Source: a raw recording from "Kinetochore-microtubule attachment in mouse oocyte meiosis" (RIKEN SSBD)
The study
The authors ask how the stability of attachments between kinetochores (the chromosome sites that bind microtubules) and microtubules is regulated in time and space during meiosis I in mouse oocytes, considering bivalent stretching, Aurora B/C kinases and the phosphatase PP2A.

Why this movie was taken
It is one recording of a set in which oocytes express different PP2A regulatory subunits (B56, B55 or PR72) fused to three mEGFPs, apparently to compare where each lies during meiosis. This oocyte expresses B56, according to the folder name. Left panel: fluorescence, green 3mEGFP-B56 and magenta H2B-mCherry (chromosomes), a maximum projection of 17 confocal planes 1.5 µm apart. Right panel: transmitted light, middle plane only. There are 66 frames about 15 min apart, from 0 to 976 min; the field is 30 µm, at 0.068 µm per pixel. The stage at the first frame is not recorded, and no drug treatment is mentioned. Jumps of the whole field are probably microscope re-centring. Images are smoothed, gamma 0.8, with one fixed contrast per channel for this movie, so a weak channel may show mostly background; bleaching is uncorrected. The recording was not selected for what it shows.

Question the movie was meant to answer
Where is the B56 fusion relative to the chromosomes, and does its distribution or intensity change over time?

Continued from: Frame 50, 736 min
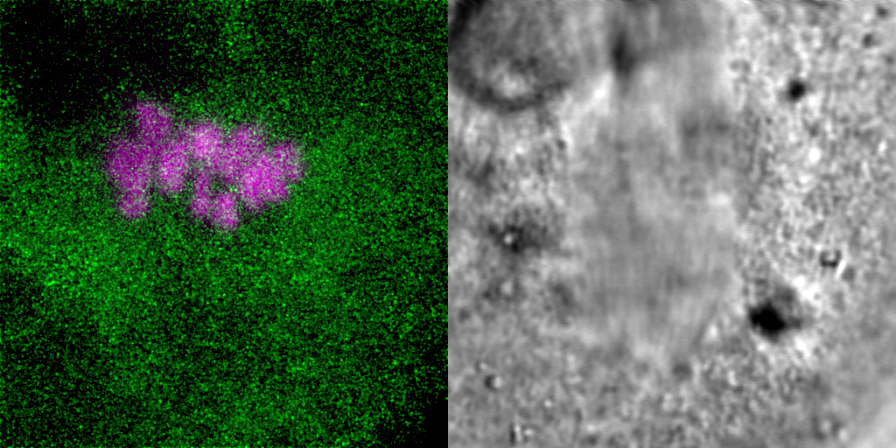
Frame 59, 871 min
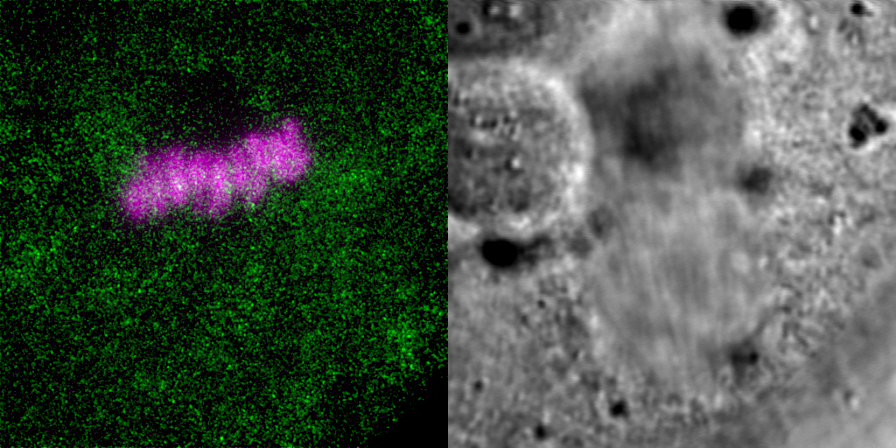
The oocyte is still holding metaphase, now with its chromosomes more tightly ordered on the equator and no separation into two sets. The bodies that protruded at 736-751 min joined the plate by about 781 min. At 826-841 min the chromosomes resolved into parallel bars 4-6 µm long, lying along the spindle fibres, and by 871 min they pack into a nearly continuous band about 13 µm long and 4-5 µm thick. Balanced pulling by kinetochore microtubules toward both poles probably aligns them. Such bars could be stretched bivalents, or dyads with arms along the axis, so their shape alone does not decide between metaphase I and II. The plate's tilt swings back and forth, so some tightening may come from viewing angle.

3mEGFP-B56 now becomes clearly enriched along the chromosomes: from 841 min a band follows the plate and is brighter than the spindle on both sides, about twofold over the lower half-spindle at 841 and 871 min. At 871 min it is a single band about 2.4 µm wide, narrower than the chromatin, at the middle of the plate rather than a row at each poleward end. Paired sister centromeres on a metaphase II equator would give this, and shugoshin-2 returns there in other oocytes [PMC12436617]; single kinetochores are not resolved. The wider dimming at 811 min followed transmitted light. B56 is lowest at a dark round body over the upper half-spindle, which excludes it.

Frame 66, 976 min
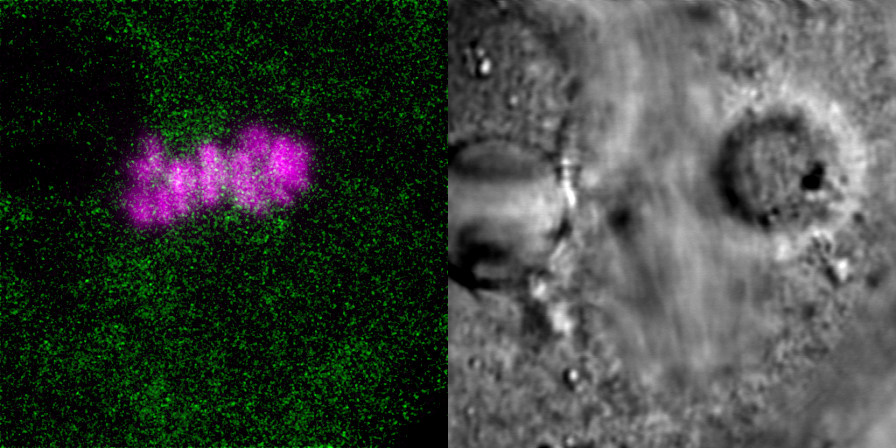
The oocyte ends the recording still in metaphase: its spindle has kept chromosomes near the equator for about 375 min without lasting segregation. At 886-901 min the plate loosened, with bodies reaching toward both poles until one end spanned 7-8 µm. They drew back by 931 min, so this was not anaphase; brief imbalances in kinetochore pulling, or tilt, could explain it. One body stood out at the plate's end at 946 min, and by 976 min the band is again compact, about 13 µm long. Fibres now show on both sides of it, as a round inclusion has shifted off the upper half-spindle. Metaphase II arrest is the more likely state; a stalled metaphase I is not excluded, with no polar body identifiable.

3mEGFP-B56 brightened through the cytoplasm at 946-961 min and fell by 976 min, again together with transmitted light, so illumination rather than protein turnover is the likely cause. The band of B56 on the plate persists in every frame and is still more than twofold above the spindle on both sides at 976 min. It stays a single central band about 3 µm wide against 4 µm for H2B-mCherry, which argues against simple bleed-through and fits a pool at or near paired centromeres. Individual kinetochore foci do not resolve.

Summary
In meiosis I, microtubules capture kinetochores, stretch bivalents and align them. Aurora B/C destabilises attachments and PP2A, targeted by subunits such as B56, opposes it. This oocyte began in prophase I arrest, with 3mEGFP-B56 kept out of the germinal vesicle. The envelope broke down between 15 and 30 min, giving B56 access to the chromosomes. Individual bivalents resolved by 105 min. At 255 min many were slim and shared a tilt, as if a bipolar spindle was stretching them. By 420-450 min all 20 lay in a stable disc, probably a late prometaphase or metaphase I plate seen end-on, and B56 had gathered at their centres. The array was lost at 465 min, when the H2B-mCherry signal halved; chromatin packed to about 9 µm by 496 min, and two groups were visible at 526 min, suggesting anaphase I. Chromosomes then scattered by 571 min, and a fibrous bipolar spindle held them near its equator from 601 to 976 min. This is probably metaphase II arrest, but with no polar body identified, prolonged or reassembled meiosis I is not excluded.

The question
The movie answers this. Most B56 is cytoplasmic: it is largely excluded from the nucleus at 0 min, enters the nuclear space by 30 min, and is later depleted around the chromosomes, clearly at 255 and 450 min. Its chromosomal share changes with stage. None is detectable through 330 min; a central excess on the bivalents is clear at 390-450 min; it is absent from 465 to 571 min; and a band on the plate is clear from 841 to 976 min. Both pools are narrower than the chromatin, and bivalents with equally bright H2B-mCherry lacked the signal at 135-210 min, so bleed-through does not explain them. Centromeres or kinetochores are the likely sites, but paired foci did not resolve. The rise before anaphase matches reported accumulation of BubR1-bound B56 at kinetochores [PMC7072534]. The repeated falls and recoveries of the whole signal (for example 300-315, 420-435 and 661-736 min) follow the transmitted light, so they reflect illumination; a slower decline cannot be separated from bleaching and depth. A B55 oocyte of the same set showed no such excess. Two other B56 oocytes showed none in meiosis I, and one showed a weak excess late, so the strength of this result varies between cells.

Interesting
1. B56 may load, leave and reload on chromosomes across the two divisions: present at 390-450 min, absent after 465 min, present again from 841 min. Shugoshin-2 is reported to leave at meiosis I exit and return in metaphase II [PMC12436617]. Confidence is moderate for the cycle, low for its cause, since the spindle's orientation and depth also changed. Kinetochore and centromere markers with full 3D stacks, and B56-binding mutants of BubR1 or shugoshin-2, would test it.

2. The spindle region probably limits how much B56 lies near the chromosomes. The depleted zone moved with them at 450 min, but organelle-free cytoplasm and optics matter too. Confidence is moderate for depletion, low for its cause. Free 3mEGFP, labelled tubulin and brief nocodazole treatment would separate bulk exclusion from B56-specific behaviour.

3. The bivalents turned together by about 20° between 420 and 435 min, keeping their neighbours. This could be spindle rotation or rolling of the whole oocyte. Confidence is high for the coordinated turn, low for its origin. Tracking spindle poles, cortex and cytoplasmic landmarks at one-minute intervals would distinguish them; if the spindle turns alone, perturbing actin would test its contribution.

